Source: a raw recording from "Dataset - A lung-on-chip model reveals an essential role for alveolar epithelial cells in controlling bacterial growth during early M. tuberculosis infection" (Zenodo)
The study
The authors infect a lung-on-chip model containing alveolar epithelial cells with Mycobacterium tuberculosis and measure fluorescence intensity over time from image stacks. Strain, treatment, host species, infected cell type and time since infection are not recorded here.

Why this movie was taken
It is one of eight small crops from two fields; the folder was collected to measure bacterial growth rates. Left: transmitted light, one z-plane (plane 14 of 14 in frames 1-3, plane 11 in frames 4-8); small fixed rings are probably chip membrane pores. Right: same area, maximum projection of 14 planes 5 µm apart. Green is inferred to be fluorescent bacteria; single rods are unresolved and the halo is out-of-focus light. Magenta is a second fluorescence channel, label unknown. 0.216 µm per pixel. Inferred step 4.5 h: frames 1-3 cover 0-9 h, then a gap of unknown length, then frames 4-8 cover another 18 h. Focus, position and brightness can jump at the join. In frames 1-3 the green object lies at the end of the z-stack and may look too dim or blurred; frame 3 has a raised green background (artefact). Contrast is fixed over time.

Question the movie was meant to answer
Does the green signal change in brightness, extent or position over time within each acquisition?

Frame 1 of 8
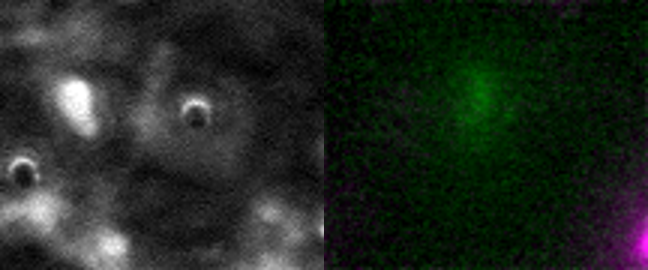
The system is a small patch of artificial alveolar wall infected with *Mycobacterium tuberculosis*. Alveolar epithelial cells live on a porous membrane; in typical lung-on-chips they face air, with endothelium on the other side. In the lung, inhaled bacilli are mostly engulfed by macrophages, where they can block phagosome maturation and multiply, but they can also enter epithelial cells. Surfactant from type II epithelial cells is the first host material they meet, and it can alter uptake and growth. Which cell is infected here is not recorded.

Fluorescence per infected site serves as a proxy for bacterial mass, provided each bacillus keeps making reporter at a similar rate. *M. tuberculosis* typically doubles in about a day, so unrestricted growth should give well under a doubling in the first 9 h and somewhat less than one in the later 18 h.

At the start, one weak, diffuse bacterial signal lies about 9 µm from a membrane pore, over a faint elongated structure in transmitted light that could be part of a host cell. This is probably a small bacterial group, but its dimness may reflect its place at the stack's end rather than low numbers. A separate object carrying the second, unidentified label sits at the field's edge, away from the bacteria, so nothing yet shows that it is their host.

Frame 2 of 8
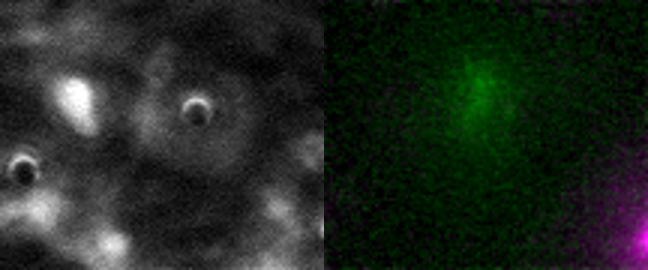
The bacterial group stays in place beside the same pore for these 4.5 h. *M. tuberculosis* cannot swim, so it moves only if its host cell or the surrounding fluid carries it; the steady position fits bacteria held in a settled cell or stuck to the surface, without telling us which. Their signal is roughly 10-20% stronger. At one doubling per day, growth would add about 14% in this time, but a small focus shift at the stack's end could do the same, so growth is not yet shown.

The host structures change more clearly than the bacteria. The faint elongated structure over the group has begun to round up at one end, with a small bright spot at the rim of the rounded part that overlaps the bacteria; the unchanged look of the pores argues against refocusing. It could be part of the host cell, though nothing labels it. At the field's edge a rounded, faintly grainy body has appeared, and a bright body below it has shifted by about 2 µm while the pores stayed almost fixed. These are probably cells or cell parts moving over the membrane, though the newcomer could also have risen into this plane. It carries no distinct bacterial signal, and the object with the second label remains far from the bacteria.

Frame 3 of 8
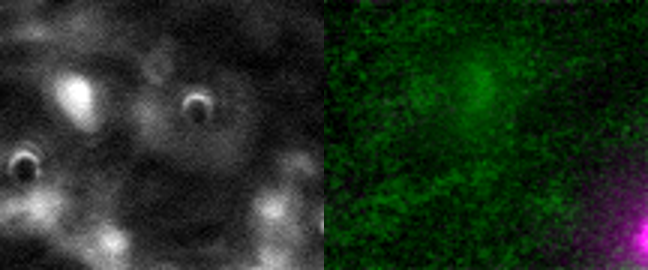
The bacterial group has not moved from its site beside the pore, so 9 h pass with no sign of spread or of transport by a host cell. Its centre looks, if anything, less distinct than before, which neither shows growth nor argues for killing: at one doubling per day the signal should have risen only about 30% since the start. The haze now across the field is an imaging artefact, not bacteria dispersing, and it makes a small change at this dim site unreadable.

The host layer keeps rearranging. The structure overlying one end of the bacterial group is now a distinct rounded body about 7 µm across with a bright spot on its rim, so it has gone from strand-like to rounded within 9 h; it may be a large vacuole or a retracted cell process, and whether it encloses bacteria cannot be told. The grainy body at the edge has moved about 4-5 µm inward, toward the bright body below it, and now looks flatter. That sideways shift supports real movement over a simple rise into this plane. About 1 µm per hour is slow for a freely crawling macrophage, so it is perhaps a cell shifting or changing shape within the layer. The object with the second label stays put, away from the bacteria.

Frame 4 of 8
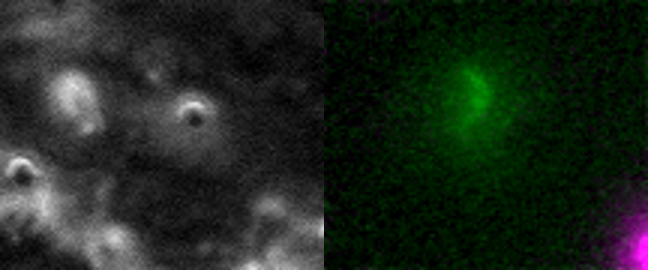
The bacterial group has persisted at its site through the gap of unknown length, still about 9 µm from the same pore. It now resolves as a curved strand roughly 10 µm long within a haze. A single bacillus is usually 2-4 µm long, so this supports the earlier guess of a small group. *M. tuberculosis* daughters often stay attached through their waxy envelopes and can form cords, which other lung-on-chip work finds in both epithelial cells and macrophages (PMC10642369). So this may be a short chain or clump, perhaps bent around something inside a host cell. The rounded body seen earlier remains only as a faint outline, and the bright spot on its rim now stands out as a granule at one end of the strand. The stronger bacterial signal could reflect growth during the gap, but the group may simply have been poorly captured at the stack's end before. This frame is therefore best taken as a new baseline.

The large bright body about 17 µm from the bacteria remains, while the grainy body is no longer distinct. Its bright neighbour is dimmer and now forms a cap over a darker centre, like one side of a rounded cell, but this plane differs, so a real change cannot be claimed. The object with the second label also persists, still apart from the bacteria.

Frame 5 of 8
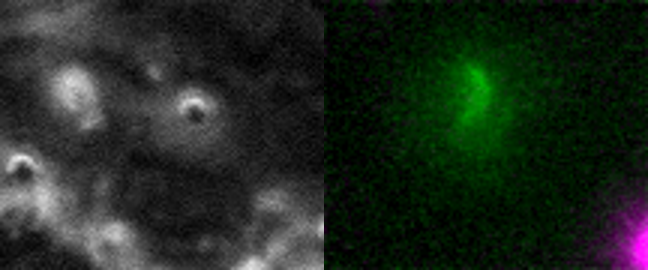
The bacterial group is probably adding mass in place. Its total signal has risen by about a quarter in 4.5 h, most clearly along the upper half of the strand, while its length and position beside the pore barely change. The surrounding haze has gained about as much as the strand. That favours more total reporter over mere refocusing, which would sharpen the strand without adding light. One doubling per day would give only about 14%, so either the bacteria divide faster than that or other factors add to the rise; higher reporter output per bacillus is one possibility, and a single step cannot settle it. The strand is hardly wider, so how the daughters are packed is still unreadable.

The bright granule in transmitted light stays at the strand's upper end, 3-4 µm long; it could be part of the clump or of a host cell. The large bright body is about 17 µm away, so it is not obviously the host. The cell layer is now quiet: its slight shift is shared by the pores, so it is not migration. The object with the second label remains separate.

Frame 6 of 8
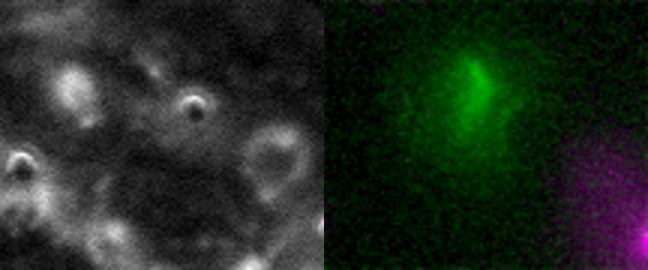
The host layer is active again: a rounded, ring-like body about 14 by 18 µm now lies between the bacteria's pore and the object with the second label. Its size suits a whole cell. One frame earlier a bright cap over a darker centre lay close by. If that cap is now the ring's upper rim, the cell has shifted about 14 µm, or 3 µm per hour; but the ring's narrow lower tip sits only about 2 µm from the cap's old place, so a cell may instead have rounded out from an anchored point, or entered this plane. The second label's signal over the ring's area has risen about sevenfold as a faint haze centred on it, while the bright edge object shrinks. That could mean a weakly labelled motile cell, perhaps a macrophage, but out-of-focus light from something labelled outside the plane could overlap it by chance.

The bacteria remain in place, still some 25 µm from this cell's rim, so no contact is visible. Their total signal rises about another 20%, with the strand gaining less than the haze in places; its bend is unchanged. This is compatible with continued growth, with some blur spreading light outward. The granule at the strand's end has lengthened from about 4 to 8 µm, roughly parallel to the strand's upper part, which suggests that it may belong to the growing clump.

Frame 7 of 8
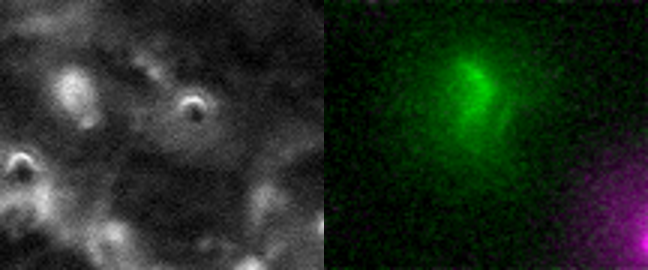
The rounded host cell has not held its shape: within 4.5 h its ring is gone, leaving a larger bright patch where its lower tip lay and a faint band running up and outward from it. The pores look much as before, so a focus change is an unlikely cause. The cell probably flattened or contracted toward a point that stayed attached, though it could have left this plane or, less likely, died. The second label's haze has shifted toward the edge object but keeps about three quarters of its strength where the ring lay. It therefore did not vanish with the ring, and its link to that cell stays uncertain.

The bacterial group is brighter by about 30% in total, with strand and haze rising together, which fits continued growth in place more than refocusing. A streak about 5 µm long on its pore side, barely hinted at before, is now clear. It could be a second chain alongside, but it lies against the pore's rim, where the pore could bend or shade the haze into such a line. The granule in transmitted light has lengthened further, to nearly 11 µm, and overlies the upper strand, supporting the idea that it belongs to the clump.

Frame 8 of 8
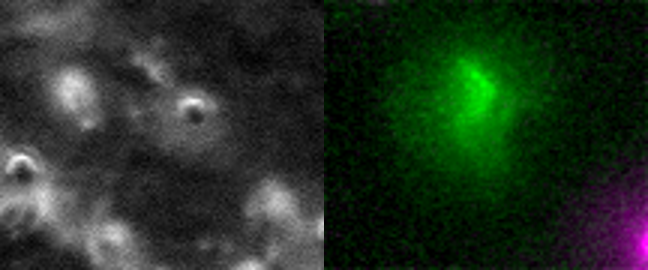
The bacterial group is still probably gaining mass where it sits. Its total signal rises about another 30%, with strand, pore-side streak, the area below and the surrounding haze all strengthening together, which favours more total reporter over refocusing. The bright core is wider than 18 h ago, about 7 instead of 5 µm, but hardly longer, as if daughters pack side by side, though blur contributes. The streak keeps its place at the pore's rim, so a second chain and an optical effect of the pore both remain possible. Across the last 18 h the peak slightly more than doubled and the total rose about 2.4-2.8-fold, without travelling. If all of that is bacterial mass and the steps are 4.5 h, the doubling time is about 12-17 h, faster than the usual 18-24 h but within the range reported inside single human macrophages (PMC13522540). Higher reporter output per bacillus could account for part of it.

The distant host cell now shows as a bright arch about 12 µm wide over a darker centre, and the faint band has gone. Its brightest part has shifted about 3 µm. It resembles the capped form seen before the ring appeared and lies within about 1-2 µm of that place, which favours a reversible shape change over flattening, without excluding early death. It stays about 33 µm from the bacteria, so nothing visible ties it to them. The second label remains separate too, leaving the bacteria's host unknown.

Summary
*M. tuberculosis* infects a lung-on-chip cell layer, and reporter fluorescence stands in for bacterial mass if output per bacillus stays steady. Bacilli cannot swim, so a group that divides where it lodged should brighten and thicken without travelling.

From 0-9 h, one weak, diffuse group stayed about 9 µm from a membrane pore, with no secure growth, while a faint host structure over it rounded up. After the gap it lay at the same site as a curved strand about 10 µm long. Over the next 18 h its core and haze brightened together, the total rising about 2.4-2.8-fold, and the core widened without lengthening, so it probably gained mass in place. The waxy envelope often keeps daughters together, which would suit this compact form.

The surrounding cells were more changeable. A grainy body shifted 4-5 µm in the first acquisition. In the second, a ring-shaped cell appeared at 9 h, lost its ring by 13.5 h and by 18 h was an arch much like the form present before the ring. No visible contact links it to the bacteria, whose host remains unknown.

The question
Yes for the second acquisition (frames 4-8): the bacterial signal rises at every step, by about 20-30%, while its position beside the pore holds within about 0.3 µm. Core and haze rise together, which refocusing alone would not easily do; frame 6 is the weakest step for the core. The peak slightly more than doubles and the total rises 2.4-2.8-fold, equivalent to a doubling in about 12-17 h if steps are 4.5 h. That is faster than the usual 18-24 h, though doublings under 16 h are reported in single human macrophages (PMC13522540). Three other infected sites in the deposit rise almost identically. This suits a shared growth pace, but a shared change in reporter output or imaging could also contribute.

In frames 1-3 position is also stable. Brightness rises slightly from frame 1 to 2, but the group sits at the stack's end and frame 3's background is raised, so growth is not secure there. The difference across the gap cannot be read as growth.

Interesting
1. The granule in transmitted light lengthens from about 3-4 µm in frames 4-5 to 8 µm in frame 6 and nearly 11 µm in frames 7-8, roughly parallel to the strand's upper part. It starts where a bright spot lay on the rim of the rounded body in frames 2-3. The clump itself may be becoming visible, or host lipid or debris may be gathering on it. At another infected site a body in transmitted light also enlarges as the bacterial signal grows, which favours the clump. Moderately sure of the overlap, unsure of identity. Test with 3D imaging and a lipid dye.

2. The bright core widens from about 5 to 7 µm but hardly lengthens, and a streak persists on its pore side. This could be cord-like packing, or growth confined by a host compartment. Low confidence, because blur widens the core and the streak lies against the pore's rim, which may bend the light. Test with high-resolution imaging plus membrane and lysosome markers.

3. Near the second-label object, a grainy body (frames 2-3), a capped form (frames 4-5), a ring (frame 6) and an arch (frame 8) appear within about 15 µm of each other. One anchored cell may repeatedly extend and contract, or separate cells may pass. The second label's haze rises about sevenfold over the ring in frame 6, but three quarters of it remains in frame 7 after the ring has gone, so the link is uncertain. Low confidence. Test with faster imaging, cell-type markers and a death dye.

